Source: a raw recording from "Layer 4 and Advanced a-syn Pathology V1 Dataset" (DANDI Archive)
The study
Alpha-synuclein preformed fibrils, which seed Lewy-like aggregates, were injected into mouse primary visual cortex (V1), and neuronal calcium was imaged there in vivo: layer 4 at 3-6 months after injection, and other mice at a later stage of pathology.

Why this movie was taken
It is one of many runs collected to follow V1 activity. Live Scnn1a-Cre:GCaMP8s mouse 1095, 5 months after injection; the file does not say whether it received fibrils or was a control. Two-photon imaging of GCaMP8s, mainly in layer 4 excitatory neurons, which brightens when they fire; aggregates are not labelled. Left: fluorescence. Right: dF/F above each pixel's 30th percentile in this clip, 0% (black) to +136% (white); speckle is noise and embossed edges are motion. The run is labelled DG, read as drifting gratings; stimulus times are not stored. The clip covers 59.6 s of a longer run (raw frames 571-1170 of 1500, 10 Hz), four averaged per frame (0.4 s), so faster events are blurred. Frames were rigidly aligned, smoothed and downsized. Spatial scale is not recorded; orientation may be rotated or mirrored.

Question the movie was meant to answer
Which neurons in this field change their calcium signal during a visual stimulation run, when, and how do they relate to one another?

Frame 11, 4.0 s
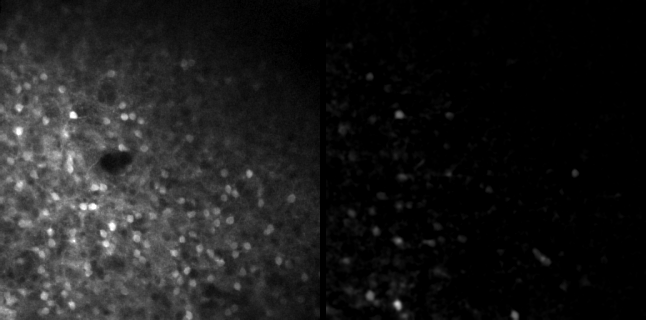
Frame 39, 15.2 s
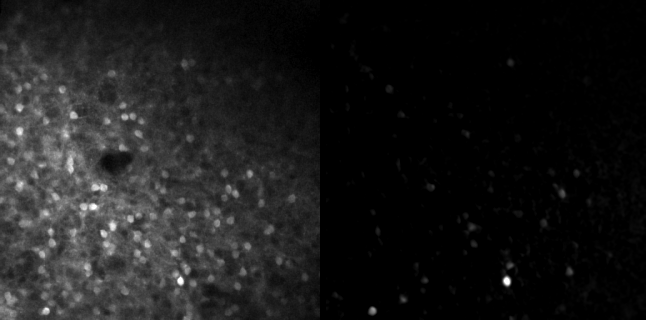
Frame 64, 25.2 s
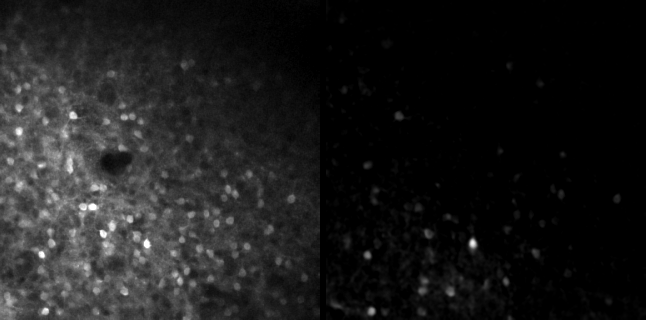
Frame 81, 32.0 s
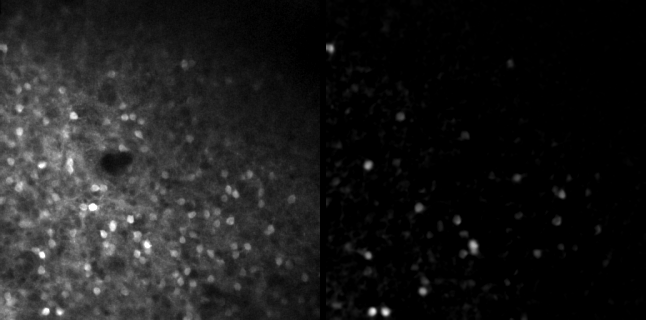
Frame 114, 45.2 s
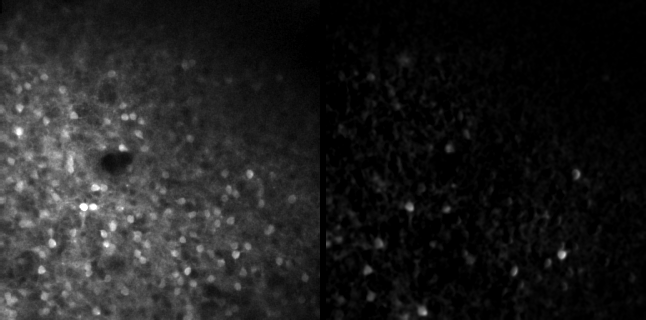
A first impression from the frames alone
A small ensemble stays active through wave troughs for many seconds, then ends almost together. One cell at the lower edge of the dense region is visible above baseline in the sampled frames from about 13.6 to 38.8 s, strengthening to saturation. Others build later, and at 37.2 s, when the diffuse signal is nearly absent, these few somata remain lit. By 40.8-42.4 s they are dark or nearly so. GCaMP8s decay is too fast to bridge 4 s troughs alone (established), so firing or raised calcium probably continues between waves. This slow envelope differs from the wave-locked bursts. Inference: slow stimulus preference, persistent excitability or a state change. Slow axial drift that resets with movement at 38-43 s is a serious alternative.

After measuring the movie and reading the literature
A few visual neurons outlast waves, then fade
In one clip from one mouse, seven visual cortex neurons stayed brighter than their later resting level between repeated four-second waves of activity, then faded within two and a half seconds of one another during tissue movement, for a reason the recording cannot show.

What is missing comes first. Stimulus times, running, pupil and spikes were not available, so neither the cause of the ending nor true activity during stimulus gaps can be tested.

What is seen is modest but real. The field brightens about every 4 s, and most cells sink back in between. Four of the five named cells stay 0.40-1.24 dF/F above baseline at the 32.8 and 36.8 s troughs and are within 0.1 by 44-48 s. The fifth is clipped and unresolved. Three cells chosen afterwards end at the same time. The seven half-falls lie at 39.2-41.6 s, inside motion blur. They are 7 of 27 sustained cells, and their starts are staggered.

Blur is not the reason: 156 quiet cells keep 1.02 of their brightness through it. A large focus change is unlikely, as none of 205 quiet cells fell by more than 0.2 log units, although spread rises and the two edge cells are less secure.

Does firing continue in the troughs? With decay set close to each cell's own ending, three of seven need continued drive at both late troughs, two at one, and two at neither. With 3.5 s decay none needs it at both. So the first reader's kinetic argument holds for some cells, under an assumption.

Is the ending shared beyond chance? In one test p=0.01, but only 7 of 15 settings reach 0.05, and 0 of 4 other grating runs show clustered endings. The active pattern of 65 cells does change sharply near 42.8 s, below all 500 shuffles. Yet with clean windows a similar change appears at 12 s, deeper than at 41 s once clipped cells are removed, and low correlations occur in all five grating runs. A second movement bout brought no switch. I therefore withdraw the claim of a distinctive handover.

The 4 s period is stable in both halves of two of the five grating runs; two more peak near 4 s but their halves disagree, and one peaks at 2.0 s. Stimulus locking is an inference.

The best reading is ordinary turnover of slowly varying V1 activity, perhaps helped by a change of state or stimulus. The nearest opened paper, PMC5030095, already reports running-dependent activity in layers 2/3 and 4. What remains is one clip's long envelopes. Nothing here bears on alpha-synuclein, because treatment is not stated. Raw 10 Hz traces with stimulus and running logs would decide.

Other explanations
(1) Stimulus order or slow tuning (about 30%): not testable without stimulus times. The main field has a 4.0 s period in both halves, so waves may follow the stimulus; staggered starts argue against simple tuning.
(2) Coincidence of independent slow cells (about 20%): threshold-dependent clustering and 0 of 4 other grating runs favour it; the floor test, 0 of 500 shuffles, argues against it for the whole population, but the comparable 12 s turnover weakens that.
(3) Axial or local shift as main cause (about 10%). For: inactive spread rises to 0.066 across 40 s from 0.028-0.038 before (0.057 later); texture round A and B drops to 0.84 and 0.87; the 48.4 s frame matches others less well (0.937-0.969); C ends 13% below its 0-4 s level (1700 to 1484). Against: of 205 quiet cells 0 fell and 3 rose by >0.2, though in the next activity band (60 cells) 1 fell and 7 rose; B, D, G and H match their 0-4 s levels within 4%; neighbours look unchanged. There is no z-stack, so this is not excluded.
(4) Slow calcium or sensor decay: sufficient for G and F, not for A, B and D at their own decay; a 3.5 s decay would explain all at one or both troughs.
(5) Blur dimming: rejected.
(6) Fibril effect: untestable, treatment not stated.

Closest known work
Nearest: PMC5030095 (passages opened), two-photon imaging of mouse V1 layers 2/3 and 4. Same: gratings, and activity that differs between running and rest, layer 4 like layer 2/3; 10% of layer 2/3 excitatory cells inhibited by locomotion in darkness. Differs: running measured and averaged over states. Left as new: only single-clip envelopes of 10-35 s that end close together, with no state measured.
PMC11015011 (passages opened): V1 ensembles with co-activated and co-inactivated cells, inactivation stronger when running. Differs: events of about 0.4-2 s tied to orientation.
PMC10060165 (passages opened): jGCaMP8 kinetics; the mouse V1 post-stimulus decay value was not in the passages read, so it does not settle the decay question.
PMC8643497 (passages opened): cortical dysfunction after alpha-synuclein seeding in the striatum, at nine months; different site and age.
PMC6458908 (abstract only): infraslow firing of single mouse prefrontal cells and its link to arousal.
PMC11076042 (abstract only): model of ensemble drift from slow excitability changes.

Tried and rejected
The first draft's claim of a distinctive handover at 42.8 s was withdrawn: clean windows show a comparable turnover at 12 s and low correlations in all five grating runs. A focus test that chose inactive cells from the whole clip was circular and was replaced. Cell E was dropped for clipping. Heatmap sequences in a check reflect sorting. Movement alone as a sufficient cause is not supported, since the second bout brought no switch.

Could processing have made it? Rigid alignment, smoothing, resizing and 0.4 s averaging cannot create 10 s envelopes that differ between neighbours, and the percentile-based panel was not used for the measurements. Clipping flattens peaks, makes trough-to-peak ratios and decay unreliable, and changes the turnover result. Averaging hides bursts inside a frame, so firing is not seen. The excerpt (59.6 of 150 s) cuts off earlier and later episodes and gives one ending only.

